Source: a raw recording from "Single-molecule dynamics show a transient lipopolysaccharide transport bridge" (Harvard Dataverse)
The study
The authors image bacteria (inferred to be live Escherichia coli) with one dye-labelled subunit, LptA, B, C, D or E, of the machine that carries LPS from the inner to the outer membrane. Other recordings alter LptC or inhibit LpxC.

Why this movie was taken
It is one of many untreated recordings made to track individual subunits. Yellow to white is labelled LptA, the periplasmic subunit (tag and dye unknown). Blue is cell bodies from one phase-contrast still taken about 26 s earlier and repeated in every frame: it cannot show change and may be slightly offset. TIRF lights only the side of each cell next to the coverslip. 150 frames, 0.10 s apart, 0 to 15.2 s, are the start of a 51 s recording; no stimulus. The crop is a spot-rich 30.7 µm square, 0.080 µm per pixel, smoothed, with static background subtracted and fixed contrast; the brightest objects saturate. There is no bleach or drift correction. Spots may vanish by bleaching, blinking or leaving the lit zone; some may be dye on the glass.

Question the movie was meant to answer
Where do LptA spots appear relative to the cells, and how, if at all, do they move or change over seconds?

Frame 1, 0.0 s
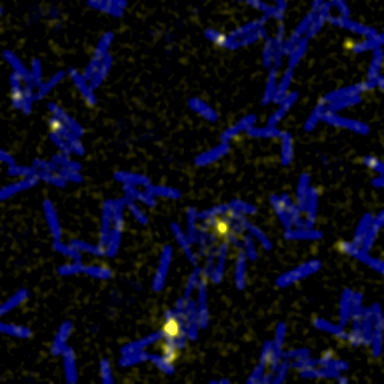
These rod-shaped bacteria, inferred to be live E. coli, must keep supplying LPS to the outer leaflet of their outer membrane. In work on E. coli, the ATPase LptB with LptF and LptG extracts LPS from the inner membrane, and LptC passes it to LptA (PMC9972910). LptA's β-jellyroll domains form a greasy groove across the aqueous periplasm to LptD and LptE, which insert LPS at the surface. Free periplasmic LptA should diffuse fast enough to smear within a 0.1 s frame, whereas LptA in a bridge should barely move. But stillness need not mean a bridge: outer-membrane proteins alone are confined, to about 0.18 µm for FepA (PMC5147803), so LptA docked only on LptD could look equally fixed.

At this moment detectable LptA is sparse: about a dozen distinct spots stand out, and most cells show none, so many labelled molecules may be absent, dark, out of the lit zone or too mobile to focus. Several spots lie on cell bodies, some near cell ends, as would fit envelope-held LptA. Two far brighter spots sit in crowded cell groups and probably contain many dyes, perhaps as aggregates or debris. A spot just beyond a cell end in the upper right could be dye on glass or an offset of the earlier cell image. One frame cannot separate bound from mobile LptA.

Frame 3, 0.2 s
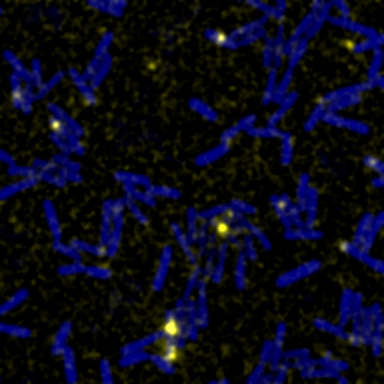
Several LptA molecules stay put over these 0.2 s, as expected if they are held in the envelope. Spots on cells at the left edge, in the neighbouring left-hand group and near a cell end at the top keep their places to within about a spot's width through all three time points. At diffusion rates measured for free periplasmic proteins in other E. coli work, typically a few µm²/s, LptA could have wandered a micrometre or more, limited by the cell's shape. These spots are therefore probably not freely diffusing LptA, but so short a time cannot separate complete bridges from slow LptA on one membrane, or from immobile aggregates.

Fainter signals are less stable: a diffuse patch on a lower-right cell is lost by 0.1 s, perhaps through blinking, movement or noise. A dim spot now appears in open space far from any cell, more likely dye or debris at the glass than envelope LptA.

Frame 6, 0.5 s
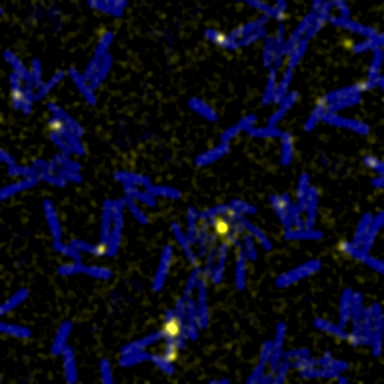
Most of the confined LptA stays where it was, extending the hold to half a second: the spots at the left edge, in the neighbouring left-hand group and near the top cell end show no clear travel. Persisting this long further disfavours free periplasmic diffusion, but still does not identify complete bridges.

Other LptA signals come up in place. One appears by 0.3 s among the crowded cells at the top and is still there at 0.5 s. Another, on an upper-right cell, was already visible at 0.1 s, dimmed at 0.2 s and has recovered in place by 0.4 s, which looks more like a blinking dye than a new arrival. A weak spot where cells meet at left centre brightens at 0.5 s. None can be followed arriving from elsewhere. Mobile LptA, too blurred to see, may have been captured at envelope sites, but a dye recovering from a dark state or entering the lit zone would look the same.

The isolated off-cell spot is gone by 0.4 s, consistent with a dye leaving the glass, blinking or bleaching, so disappearance alone cannot be read as bridge disassembly.

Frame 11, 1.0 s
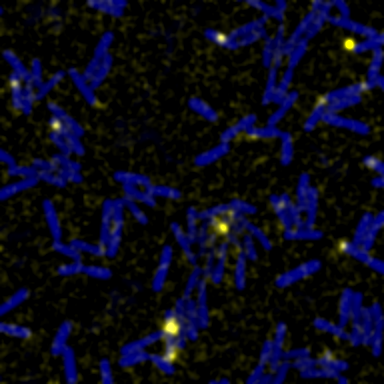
Envelope-held LptA now shows mixed fates. The spots near the top cell end, in the neighbouring left-hand group and on the upper-right cell keep their places to 1.0 s, so their LptA is probably still bound, whether in a complete bridge or on one membrane.

The left-edge LptA holds position through 0.8 s, is nearly lost at 0.9 s, then a spot appears about 0.9 µm away in the same cell group at 1.0 s. One LptA may have let go, diffused too fast to see and been recaptured, but one molecule going dark as another appears would look the same. The LptA among the crowded cells at the top is gone by 0.7 s, and the one where cells meet at left centre fades unevenly by 0.9–1.0 s; release or bleaching could explain either.

The spot beyond the upper-right cell end nearly vanishes, then flares in place, and the bright central one dims. Such fluctuations probably reflect dye behaviour, a warning against reading brightness as bridge assembly or loss.

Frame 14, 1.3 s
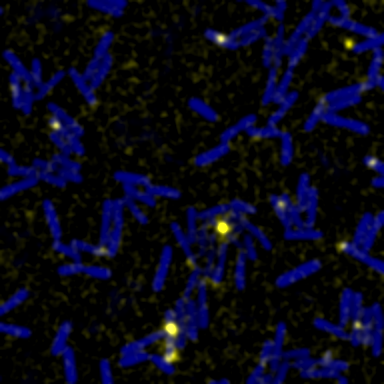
Some envelope-held LptA stays in place while other LptA signals prove brief. The spots near the top cell end and in the neighbouring left-hand group have now held position for 1.3 s, and LptA on cells at right centre and the right edge also stays put, favouring a bound state without showing whether the bridge is complete.

The left-edge LptA does not settle after its 1.0 s reappearance: between 1.0 and 1.3 s it dims and its centre shifts roughly 0.4 µm along the cell group, always as a single spot. LptA moving slowly in the plane of one membrane would do this, though a second, dimmer label taking over could too. The upper-right cell's LptA weakens in place. LptA along a cell edge at upper centre looks elongated, then compact, then diffuse, before nearly vanishing by 1.3 s; it may be briefly slowed LptA, though noise could distort so weak a signal.

A signal returns where cells meet at left centre, so its earlier fading was probably blinking or site re-occupation rather than permanent bleaching. A new spot also appears among the lower-right cells, with no visible approach.

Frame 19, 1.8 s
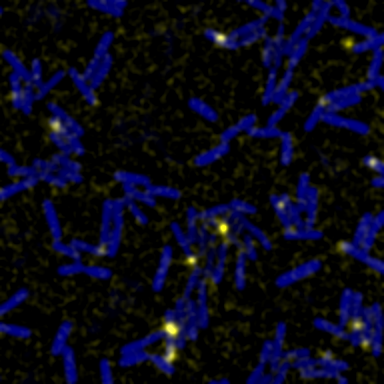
Envelope sites keep gaining and losing detectable LptA while a stable subset stays held. The clearest gain is beside a cell end at the lower-left margin of the central group: a faint LptA signal at 1.3 s strengthens over about 0.2 s, then stays in place to 1.8 s. Mobile LptA may have been captured there, but stepwise dye recovery could look the same.

The left-edge LptA behaves differently. It pauses at about 0.6 µm from its original site, bright at 1.5 s, then shifts about 0.6 µm along the cells between 1.6 and 1.8 s, dimming but remaining one spot. LptA loosely attached to one membrane would wander this way, although two labels alternating could mimic it.

LptA on the upper-centre cells is compact only at 1.5 s and gone at 1.6 s, perhaps a failed or very brief encounter with the envelope. LptA near the top cell end, in the neighbouring left-hand group and at right centre remains confined, extending the longest holds to 1.8 s. The bright central object dims in place, and faint patches flicker around it at 1.6–1.7 s; they could be mobile LptA, but cannot be linked into a track.

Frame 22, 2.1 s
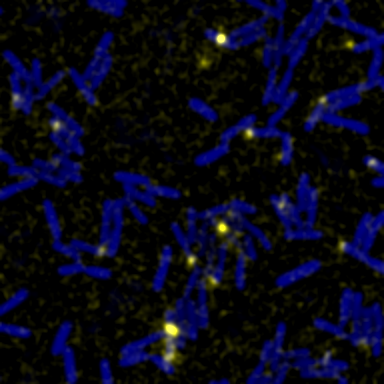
Detectable LptA keeps turning over at the envelope. Where two cells of the upper-centre chain meet, a compact LptA spot appears at 2.1 s, with none there at 2.0 s. Mobile LptA may have been captured within one frame, but a broad off-cell spot also appears at 2.1 s below the top cell end, so sudden appearance alone does not show capture. Better supported is weak LptA at the lower end of the central group, visible near one place from 1.9 to 2.1 s.

Conversely, the lower-right cells' LptA is clear through 1.9 s and lost by 2.0 s. That abrupt loss fits a single molecule releasing or its dye bleaching or blinking.

LptA near the top cell end and in the neighbouring left-hand group remains confined, now for 2.1 s. The top signal brightens in place, perhaps because a second labelled LptA joined or the dye's emission changed. On the upper-right cell, a second patch lies along the body at 2.0 s, too brief to count as movement.

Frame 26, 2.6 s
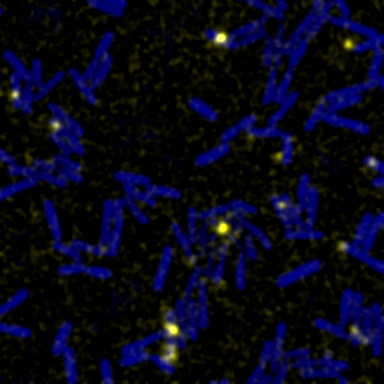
LptA detaches, or its dyes go dark, at several envelope sites, while the longest-held molecules remain. LptA at the upper-centre chain junction stays put from 2.1 to 2.4 s, then drops to about a third of its brightness by 2.6 s, without vanishing completely. Partial release is possible, but a dimming dye or a weaker neighbour would look similar, so this 0.3 s is not a binding time. The off-cell signal is gone by 2.2 s.

The upper-right cell's LptA weakens after 2.3 s, and signals at left centre and the lower-left margin of the central group fade in place. None is seen travelling away, as expected if released LptA blurs, but dye loss would look identical.

Left-edge LptA becomes more compact and drifts about 0.3 µm by 2.6 s, still one spot, fitting slow movement along one membrane better than a firmly held bridge. Lower-right cells regain LptA signal from 2.4 s, and by 2.6 s two spots about 1.1 µm apart are visible together, so at least two labels light up there. LptA at the top, left-hand group and right centre holds position to 2.6 s.

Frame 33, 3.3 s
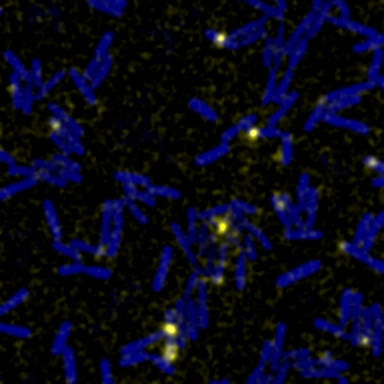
LptA brightens again at the upper-centre chain junction, but not at quite the same point. A weak signal lingers at the first site from 2.7 to 3.0 s; at 3.1 s a broader signal appears about 0.5 µm along the chain, then becomes bright and compact at 3.2 and 3.3 s. One LptA may have slid along the envelope, the blur at 3.1 s being its movement within a frame, or a second labelled LptA may have lit up nearby.

Among the lower-right cells, a new hold begins. Two LptA spots are visible at 2.6–2.7 s, then only the outer one remains, compact and in place to 3.3 s. Since both were seen together, the outer LptA need not have come from the inner site.

The object beyond the upper-right cell end stays bright through 2.9 s and is gone by 3.0 s, an abrupt loss that fits bleaching, blinking or a dye leaving the glass. Left-edge LptA drifts back about 0.4 µm along the cells from 2.6 to 2.8 s, then fades out by 3.0 s. LptA near the top cell end, in the left-hand group and at right centre remains confined to 3.3 s, despite changing brightness.

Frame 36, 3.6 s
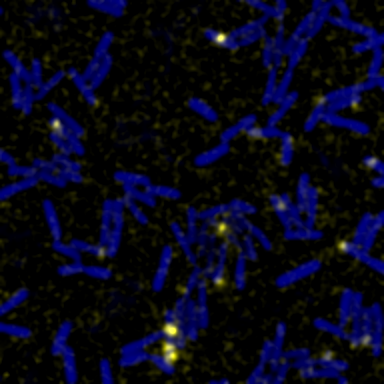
LptA at the upper-centre chain junction loses its compact hold. It stays bright and tight through 3.4 s, then drops and widens along the cell at 3.5 s, and at 3.6 s leaves a faint smear about 0.2 µm farther along. One LptA may have loosened from its site and begun moving along the envelope, or one dye may have gone dark and exposed a weaker neighbour; the shift alone is too small to decide. This bright spell sat about 0.4 µm from the first one, and some signal persisted between them, so it is not clean evidence for repeated short binding at one site.

Another LptA-like signal beside the last cell of that chain is compact at 3.4 s, weaker at 3.5 s and nearly gone at 3.6 s. Among the upper-right cells, a second spot appears at 3.5 s and is still there at 3.6 s, about 2.7 µm from the first, which is still visible, so it is a separate label rather than that molecule relocating. LptA near the top cell end, in the left-hand group and at right centre remains confined to 3.6 s.

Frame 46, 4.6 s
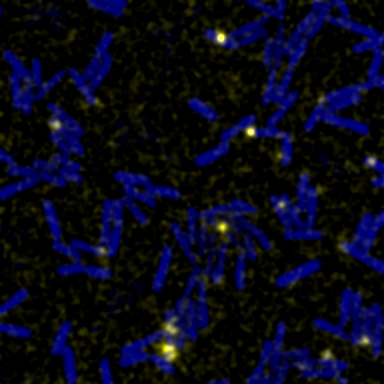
LptA at the upper-centre chain junction gives the clearest sign yet of slow movement along the envelope. A bright, compact spot is back by 3.7 s, then glides about 0.6 µm along the chain between 3.9 and 4.3 s, step by step, before resting there to 4.6 s. It stays one spot of ordinary width, and nearly as bright until it dims at 4.3 s, which fits a single LptA on one membrane better than two neighbours exchanging brightness, though two unresolved labels remain possible.

The second LptA in the upper-right cells is also unsettled. It is brightest at 3.9–4.0 s, blurs at 4.1–4.2 s, reappears at 4.3 s about 0.8 µm along the cells as an elongated spot, shifts back about 0.4 µm by 4.5 s and is lost by 4.6 s. Only one spot is seen at a time, so wandering LptA is plausible, as are alternating labels.

LptA beside the last chain cell flickers in place. LptA near the top cell end, in the left-hand group and at right centre remains confined to 4.6 s. One lobe of the brightest lower object drops after 4.4 s, probably dye loss.

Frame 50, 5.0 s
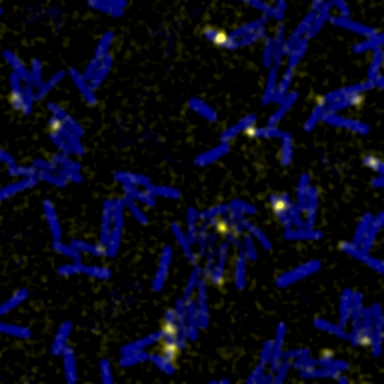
LptA returns to the left-edge envelope site: the site is dark at 4.7 s, a spot emerges at 4.8 s, and by 4.9–5.0 s it lies within about 0.25 µm of where LptA sat at the start. No clear approach is visible, so this could be capture of LptA at a favoured site or a held dye recovering.

At right centre, the held LptA brightens sharply between 4.6 and 4.7 s and stays bright without shifting. A second labelled LptA may have bound within the same unresolved spot, but a dye changing state needs no bridge assembly.

In the upper-right cells, the second LptA returns at 4.8–5.0 s, up to about 1.4 µm from its 4.3 s position and about 0.3–0.6 µm from where it first appeared. With still only one such spot visible at a time, LptA wandering along the cell becomes more plausible, although several labels lighting in turn could do the same.

LptA at the upper-centre junction remains to 5.0 s, extending its latest bright spell to about 1.3 s. LptA near the top cell end and in the left-hand group stays confined, while that beside the last chain cell flickers in place.

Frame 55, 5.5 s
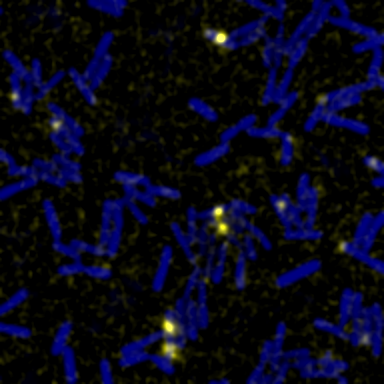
LptA leaves, or goes dark at, several envelope sites while a new hold appears in the central group. The upper-centre junction's LptA, bright at 5.0 s, is lost by 5.1 s without a visible track, ending a bright spell of roughly 1.3 s and about 3 s of signal along that stretch of the chain. Release into fast diffusion or one-step dye loss would both look this abrupt.

In the central group, an LptA signal fades to a blur at 5.2 s and is compact again in the same place at 5.3 s, more likely blinking than unbinding and recapture. A second signal about 1.2 µm away is faint from 5.3 s and bright by 5.5 s; both are then visible, so it is a separate label, perhaps newly captured.

In the upper-right cells, the second LptA is bright at 5.2 s and lost by 5.3 s, just as a spot appears about 2.6 µm away. That leap within 0.1 s is too far for a few µm²/s of diffusion, so another label lighting up is likelier. The right-centre LptA keeps its place but drops sharply after 5.3 s. LptA near the top cell end and in the left-hand group remains confined.

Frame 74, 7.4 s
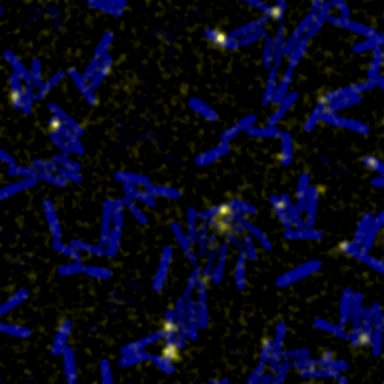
The longest-held LptA now shows that a signal can dim strongly without its site changing. Near the top cell end, LptA dims at 6.1 s, nearly disappears at 7.1 s to leave a faint neighbouring patch, and is bright in its old place at 7.4 s. Blinking explains this more simply than release and rebinding, so many of the brief losses I noted need not be bridge disassembly.

In the central group, the newer LptA holds one place at steady brightness from 5.5 to 6.7 s, then drops within 0.1 s; from 7.2 s a spot builds about 0.5 µm away. Release and recapture nearby is possible, as is a different label. Its older neighbour fades more gradually, as a site with several dyes would.

At the lower end of the central group, the LptA first seen at 1.9 s is lost by 6.9 s, ending about 5 s in place apart from a brief gap at 5.5–5.6 s, and the left-centre signal disappears at about 6.1 s. Near the top edge, where cells meet, LptA lights abruptly at 6.8 s and holds to 7.4 s. LptA in the left-hand group, left edge and right centre stays confined.

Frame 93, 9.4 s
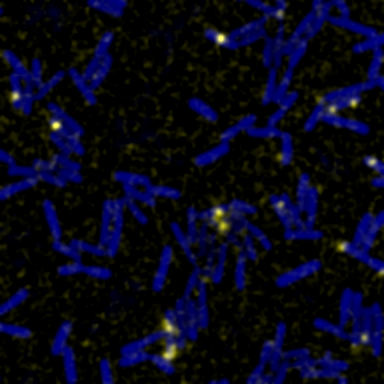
The central group's newer LptA returns to its old site and holds firmly. A spot about 0.5 µm away at 7.3–7.5 s gives way to one back at the original place by 7.8 s, which then stays steady to 9.4 s. One LptA leaving and re-docking fits, though two labels taking turns would too.

Upper-right envelope sites are occupied in changing combinations. The familiar left-hand signal flickers throughout, bright at 8.1 and 9.1 s; at 8.1 s other LptA spots lie about 1.0 and 1.7 µm away. At 9.3 s a right-hand site lights abruptly, and by 9.4 s two compact spots sit about 1.2 and 2.6 µm from the faint left-hand one. Spots seen together must be separate labels.

Near the top cell end, two labels are resolved at 8.6–8.7 s, nearly 1 µm apart, so this site's apparent long hold may be shared by several molecules. Where cells meet near the top edge, LptA is clear until about 8.2 s, lost by 8.4 s and only weak afterward. LptA in the upper-left group flares once at about 8.1 s. The longest single-site holds, in the left-hand group and at right centre, now span over 9 s, supporting stable attachment without proving complete bridges.

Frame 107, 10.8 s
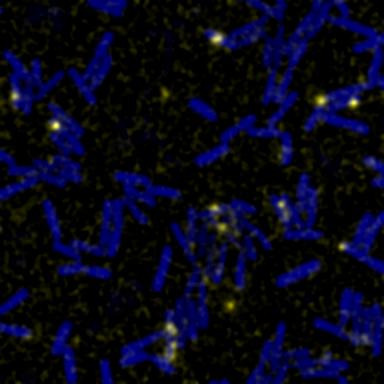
LptA near the top cell end again separates into two labels: from 9.7 to 10.1 s two spots sit side by side, roughly 0.8 µm apart, then one or the other dominates. Alternating fluorescence explains the small shift by 10.8 s without a travelling bridge.

Among the upper-right cells, LptA at the right-hand site stays put from 9.4 to 10.8 s. Its middle neighbour is gone by 9.7 s. The left-hand site stays weakly lit throughout and merely flares at 10.8 s, so its brightening is no sign of a hop.

Right-centre LptA holds while a dimmer, blurred patch lies about 0.9 µm along the cell at 10.4 and 10.7–10.8 s. Both are visible together, so it is a second label, possibly mobile LptA smearing during each exposure. The right-edge LptA dims from 10.4 s and is barely visible at 10.8 s, still in place. The central group's newer LptA stays bright and fixed to 10.7 s, about 3 s since it returned, then weakens.

Below the central group, an off-cell label flickers in place from 9.5 s. It is probably dye on glass, and shows that flicker requires no bridge turnover.

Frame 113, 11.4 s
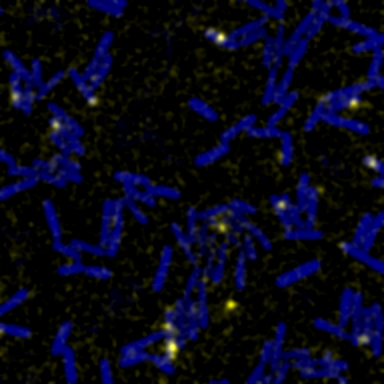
Envelope-held LptA becomes detectable at a cell end in the upper-left group, appearing by 11.2 s and holding there to 11.4 s. A signal about 1.7 µm away on the neighbouring cell comes up first, at 11.1 s, which could suggest travel and capture, but it lies on a different cell and a trace remains at 11.4 s, so two separate labels are more likely.

At right centre, the second label behaves like mobile LptA. The blurred patch part-way along the cell has faded by 11.0 s; a soft signal then appears near the far end at 11.1 s, and a compact spot about 1.9 µm from the held LptA at 11.2 s, gone by 11.3 s. LptA may have slid along the cell and docked for a moment, though separate labels flashing in turn would look similar.

The right-edge LptA brightens again at its old place by 10.9 s, so its dimming was dye behaviour or a changing number of labels, not a departure. The central group's newer LptA is lost by 10.9 s without a track. In the upper-right cells, the left-hand LptA subsides from its 10.8 s flare, while the right-hand one holds to 11.4 s. The off-cell dye dims and flares again in place.

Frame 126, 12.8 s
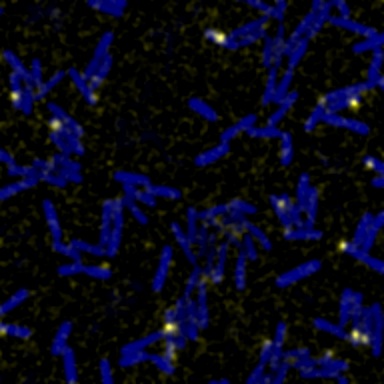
LptA becomes detectable at a second envelope site among the lower-right cells: by 11.7 s two spots sit about 0.7 µm apart, and both persist to 12.8 s. Seen together, they must be separate labels. The newcomer may be captured periplasmic LptA or a held dye recovering.

At right centre, the upper LptA holds while a blurred patch lies about 1.3 µm along the cell at 12.1–12.2 s; a compact spot about 1.7 µm away then forms at 12.3–12.4 s and fades at 12.5 s. This repeats the 11.2 s sequence, as mobile LptA pausing briefly near the far end would, though several blinking labels could imitate it.

The right-edge signal drops after 11.5 s and its centre settles about 0.3 µm away, so two LptA labels probably shared that spot and one was released or bleached. The central group's older signal flares at 11.8 s, then fades to a diffuse patch by 12.5 s and is nearly gone by 12.8 s, probably as its remaining dyes are lost. In the brightest lower object, one lobe drops between 11.6 and 11.8 s. The off-cell dye fades by 11.9 s to a faint glimmer. LptA in the left-hand group, at the left edge and on the upper-right cell stays confined.

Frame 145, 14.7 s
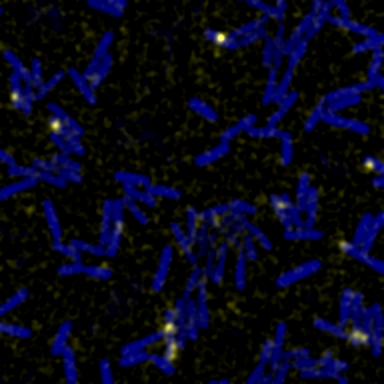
The upper-right cell's LptA ends one of the clearer long stays in this movie. It has held its site to within about 0.03 µm since 9.3 s and is bright to 13.8 s, then halves in brightness at 13.9 s. From 14.0 to 14.3 s the faint remnant appears up to about 0.5 µm from the site, spread along the cell at 14.1 s, and it is gone by 14.4 s. Tethered LptA may have been released and begun sliding along one membrane, but dye loss exposing dimmer neighbours would look similar. Either way, its stay of about 4.5 s is only a lower limit on binding.

At right centre, the far-end LptA is compact again from 13.1 to 13.4 s, its longest pause there, before vanishing. At the top cell end, the outer label fades after 13.1 s while the inner one brightens by 14.1 s, without a travelling spot. On the paired cells left of the central group, weak LptA stays put from 13.2 s, a possible new hold.

Signal returns beside the last chain cell from about 13.3 to 14.3 s, just outside its outline. Recurring there, it could be blinking dye on glass. LptA in the left-hand group stays confined to 14.7 s.

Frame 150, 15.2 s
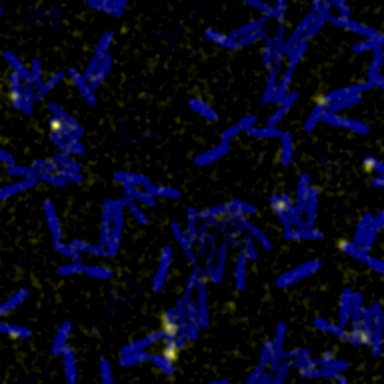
LptA near the top cell end goes from bright at 15.1 s to nearly invisible at 15.2 s, without first spreading or moving along the cell. A loss within 0.1 s fits one dye switching off, or one LptA released into fast diffusion. This site has dimmed deeply and recovered before, and no later frame shows whether it recovers again, so blinking is at least as likely as bridge breakage.

Among the lower-right cells, the inner of the two LptA spots drops from 15.0 s and is nearly gone at 15.1 s, ending a stay of about 3.3 s, while the outer one stays. The weak LptA on the paired cells left of the central group is lost by 14.9 s, after about 1.6 s. In the upper-right cells, the left-hand LptA flares at 14.9 s and then dims in place to 15.2 s; it has flickered there all along, so this is more likely dye behaviour than a new capture.

LptA in the left-hand group and at the left edge, right centre and right edge stays confined. Over these 15 s, detectable LptA mostly holds or flickers at fixed sites, with a few short excursions of about 0.5–1 µm along cells but no convincing long-range track; complete bridges remain unproven.

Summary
In established models, *E. coli* uses LptB, F and G to extract LPS from the inner membrane. LPS then passes through LptC and a periplasmic LptA bridge to LptD and LptE at the outer membrane (PMC9972910). A bridged LptA should be nearly immobile, while free LptA should blur within one exposure. But outer-membrane proteins are themselves confined (PMC5147803), so LptA docked only on LptD could also look fixed.

Over 15.2 s, detectable LptA was sparse and mostly held at fixed sites. LptA in the left-hand group, at right centre and at the right edge was present throughout; the left-hand spot scattered only about 0.03 µm. The left-edge site was lit to 0.8 s, dark from 3.0 to 4.7 s, then held from 4.8 s to the end; an outer lower-right site held from 2.7 s. Other stays were shorter: about 5 s at the lower end of the central group (1.9–6.8 s), 3 s at a central site (7.8–10.7 s) and 4.5 s at an upper-right site (9.3–13.8 s). The top-end site held at least two labels (8.6–8.7 and 9.7–10.1 s) and went dark at 15.2 s. The bright central object faded to near background by about 13.5 s, probably through cumulative dye loss.

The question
The movie answers this partly. About nine in ten spot detections lie within 0.3 µm of a cell, although such zones cover only about 40% of the field; a few lie off cells and may be dye on glass. Most spots stay within about a spot's width, flicker, and appear or vanish in place. A minority shift: LptA glided about 0.6 µm along the upper-centre chain (3.9–4.3 s), wandered along the left-edge cells (1.0–2.9 s) and shifted up to about 1.4 µm in the upper-right cells (3.5–5.2 s). Neighbouring labels taking turns could explain some of this, and I saw no convincing long-range track. Two other untreated LptA recordings looked similarly still. In one untreated recording each, outer-membrane LptD was at least as still, whereas inner-membrane LptC wandered far more: about 40% of its tracks spread over 0.2 µm, against 9% here and none for LptD. Held LptA thus behaves like an outer-membrane component, as bridge-bound or LptD-docked LptA would. The movie cannot say whether bridges are complete, or separate release from blinking, bleaching or leaving the lit zone.

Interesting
1. LptA may pass through a loosely attached state. It glided along the chain as one spot of ordinary width (3.9–4.3 s), and after a 4.5 s hold an upper-right signal halved, then strayed up to 0.5 µm before vanishing (13.9–14.4 s). Half a bridge might break and leave LptA on one membrane. Confidence is low to moderate for the glide and low for the rest, because dim neighbours can mimic it. Faster imaging, and LptA mutants unable to bind LptC or LptD, could test it.

2. Some sites seem to be reused: the left-edge site relit within about 0.25 µm at 4.8 s, the central one at 7.8 s after 1.1 s away, and the far end of a right-centre cell at 11.2, 12.3 and 13.1 s, the first two after a blurred patch part-way along. Export sites might recapture LptA. Confidence is low, because blinking mimics this. Two-colour LptA and LptD imaging with a fixed-cell blinking control would test it.

3. Stays ranged from fractions of a second to at least 15 s, so brief docking and stable attachment may coexist. Confidence is low to moderate: dye loss shortens stays, and unresolved neighbours lengthen them, as the 0.3 µm step at the right edge after 11.5 s shows. Time-lapse imaging at several exposure intervals would separate bleaching from unbinding.

